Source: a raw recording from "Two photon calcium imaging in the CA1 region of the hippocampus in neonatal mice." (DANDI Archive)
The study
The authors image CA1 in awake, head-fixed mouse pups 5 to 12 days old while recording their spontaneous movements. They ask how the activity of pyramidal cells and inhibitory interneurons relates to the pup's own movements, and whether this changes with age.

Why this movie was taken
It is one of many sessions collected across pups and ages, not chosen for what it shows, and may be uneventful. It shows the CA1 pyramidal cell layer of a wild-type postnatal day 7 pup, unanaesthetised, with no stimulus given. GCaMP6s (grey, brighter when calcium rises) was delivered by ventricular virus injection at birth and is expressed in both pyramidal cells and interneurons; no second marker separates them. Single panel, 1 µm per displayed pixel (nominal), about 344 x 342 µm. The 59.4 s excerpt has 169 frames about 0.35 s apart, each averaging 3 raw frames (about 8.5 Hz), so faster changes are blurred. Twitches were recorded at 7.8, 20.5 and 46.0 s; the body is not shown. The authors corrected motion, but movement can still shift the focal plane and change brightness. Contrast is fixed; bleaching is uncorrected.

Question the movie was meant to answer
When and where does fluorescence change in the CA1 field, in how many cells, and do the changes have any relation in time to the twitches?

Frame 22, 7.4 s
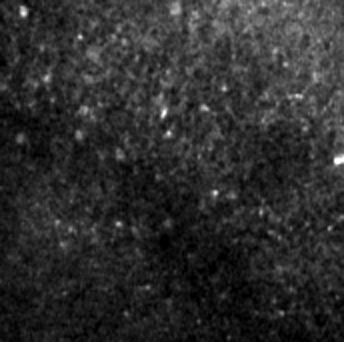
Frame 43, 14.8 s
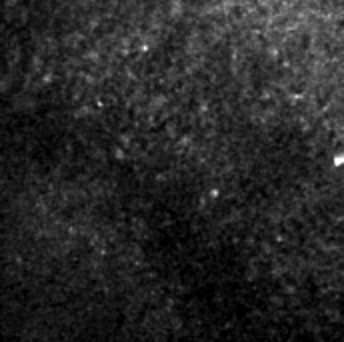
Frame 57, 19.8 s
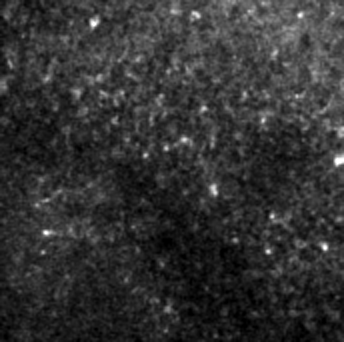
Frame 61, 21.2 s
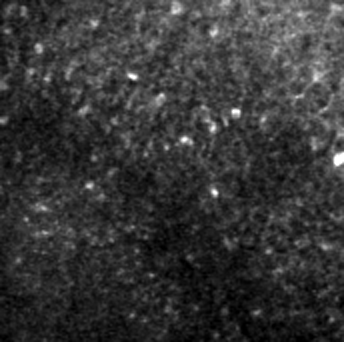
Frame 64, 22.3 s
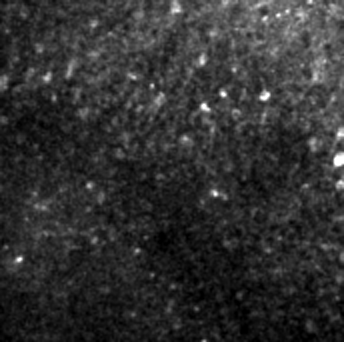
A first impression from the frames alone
One possibly branched cell may be active around all three twitches and start before each. The notes describe a corner cell at 20.2-22.3 s and another toward the corner at 43.1-49.9 s without linking them. In the close-ups both lie at the same place, and a hazier profile is there at 6.7-8.5 s. So one neuron appears active around all three twitches: faint at 6.7-7.4 s before the 7.8 s twitch, visible at 20.2 s before the 20.5 s twitch, and bright by 43.8 s before the 46.0 s twitch. It is weaker at the twitch-free recruitments near 30 and 58 s. Branching processes at 21.2 s make an interneuron or an early-maturing hub-like cell conceivable. This is an inference; the first episode is weak, and focus could reveal the cell.

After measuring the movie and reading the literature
One pup brain cell joins three twitch-time bursts
In one minute from one week-old mouse pup, a single hippocampal cell brightened around 3 of 3 recorded twitches, starting before each, but inside bursts of many cells that were already building, and no more cells did this than chance sharing of those bursts predicts.

What is missing comes first. Three twitches in one minute cannot establish a twitch-linked cell, no GABAergic marker exists for this wild-type pup, and nothing was manipulated. The one decisive test possible here, coincidence above chance, came out against a special cell.

The observation holds. One soma about 13 um wide, at x 318, y 77, brightens around 3 of 3 recorded twitches. Its shape matches across episodes (footprint correlations mostly 0.8-0.9). It starts to rise at about 5.7, 19.8 and 41.7-43.1 s, before twitches at 7.8, 20.5 and 46.0 s. Without smoothing the lead is weak at the first twitch, one or two frames at the second, and clear at the third. At the first twitch the larger step comes afterwards. In 2 of 2 twitch-free recruitments the cell is at baseline, not merely weaker.

Could processing have made this? Averaging three raw frames blurs 0.35 s; it could affect the short second lead but not leads of 2-4 s. Focus is unlikely: the 40 brightest quiet-time structures change by 0.89-1.09 before twitches while the cell rises 2- to 13-fold, though axial motion was not measured directly. The third peak saturates in part. The excerpt is short; its first movement falls near 7.8 s, as in several sister clips, which suggests selection around a movement. Unrecorded movements cannot be seen.

The best explanation is ordinary membership of network bursts. Active profiles were already increasing before each twitch, although this rise is only marginal against shifted twitch times (p=0.047; p=0.11 for the level one second before). Of 222 profiles, 2 were active before all three twitches, 2.09 expected; 10 around all three, 10.4 expected. Six of those ten were also silent at 30 and 58 s. The cell's onset is mid-pack, with 29-52% of responders earlier.

One measurement goes the other way. The cell has the highest population coupling among 52 long-active profiles, and stays high without the third event. A strongly coupled or hub-like cell is therefore possible, but it does not lead the bursts and was picked by eye. Its branches are convincing in only a few frames, and the haze above is at least partly a separate structure.

In the other P7 pyramidal-layer movie, activity rose before 4 of 4 twitches and one profile joined all four, not above chance. The nearest known result is near-random recruitment of CA1 cells into bursts at P11 (PMC9762703). The source paper describes movement-linked synchrony before P9. What is left as new is one example cell.

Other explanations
1. Twitch-related or pre-motor cell: about 5%. For: 3 of 3 twitches, absent in 2 of 2 twitch-free events, shift p=0.036. Against: coincidence at chance (2 of 222 against 2.09), population passes the same shift test, lead varies (about 2, 0.7 and 3-4 s), larger step after the first twitch.

2. Strongly population-coupled or hub-like neuron, possibly GABAergic: about 12%. For: highest coupling of the 52 long-active profiles, some arms. Against: it does not lead (mid-pack onset, lag -0.35 to +0.7 s), was picked by eye, three events, no marker, no causal test.

3. Focus or movement artefact: about 2%. For: 6 of the 40 brightest quiet-time structures correlate with the cell above 0.5, and these may themselves be active; axial motion cannot be measured directly. Against: the 40 have a median correlation of -0.10, pre-twitch brightness ratios of 0.89, 1.09 and 1.02, against 4.0, 2.2 and 12.6 for the cell; lateral shift 0.2 px or less.

4. Different overlapping cells: about 1% for the soma, but likely for the haze and some 'branches'.

5. Unrecorded small movements before the annotated twitch starting the bursts: not excluded, compatible with the best explanation.

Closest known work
Nearest: PMC9762703 (opened). In vivo CA1 imaging at P3-4, P10-12 and P17-19; network bursts at P11 recruit pyramidal cells in a virtually random manner, with many cells significantly coupled to the population. Same: chance-level recurrence plus population coupling. Differs: age, nitrous oxide in most recordings, no per-twitch analysis in the passages read. Left as new: only that one P7 cell shows this around three twitches.

PMC9363116 (opened): same dataset; movement-linked synchrony before P9 and counts of movement-associated cells. Differs: emphasis on post-movement activity; no such single cell in the passages read.

PMC7486410 (opened): early-born GABA cells in CA1 as hubs; stimulating 3 of 6 changed burst rate in slices. Differs: marked and stimulated cells.

PMC4949683 (opened): maturation of early-born GABA hub cells, mainly CA3. Loose resemblance.

PMC10217913 (opened): neonatal rat, movements thought to trigger early sharp waves by sensory feedback; opposite order to the rise before annotated twitches.

PMC11082381 (search result only): entorhinal excitation precedes early sharp waves.

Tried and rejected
Different cells at the same place (footprints). Lateral or focus motion: a check shifts; a check used five hand-placed structures, one of which (labelled soma 233,210) was misplaced, so it is replaced by the 40 brightest quiet-time structures in a check. Weaker activity at 30 and 58 s (it is baseline). Twitch coincidence above chance (not found; the same test gave p=0.004-0.014 for 'around all twitches' in rec_15974707 at threshold 4, so it can detect excess). Leading the population (mid-pack). The first detection (487 peaks) included neurites and repeated parts: 3 before all three, about 3.1 expected from the product of its fractions; its circular-shift null (27 observed, 6.7 shuffled) destroys shared bursts and is not used. Counts are bright profiles, not verified cells; the independence null treats them as separate.

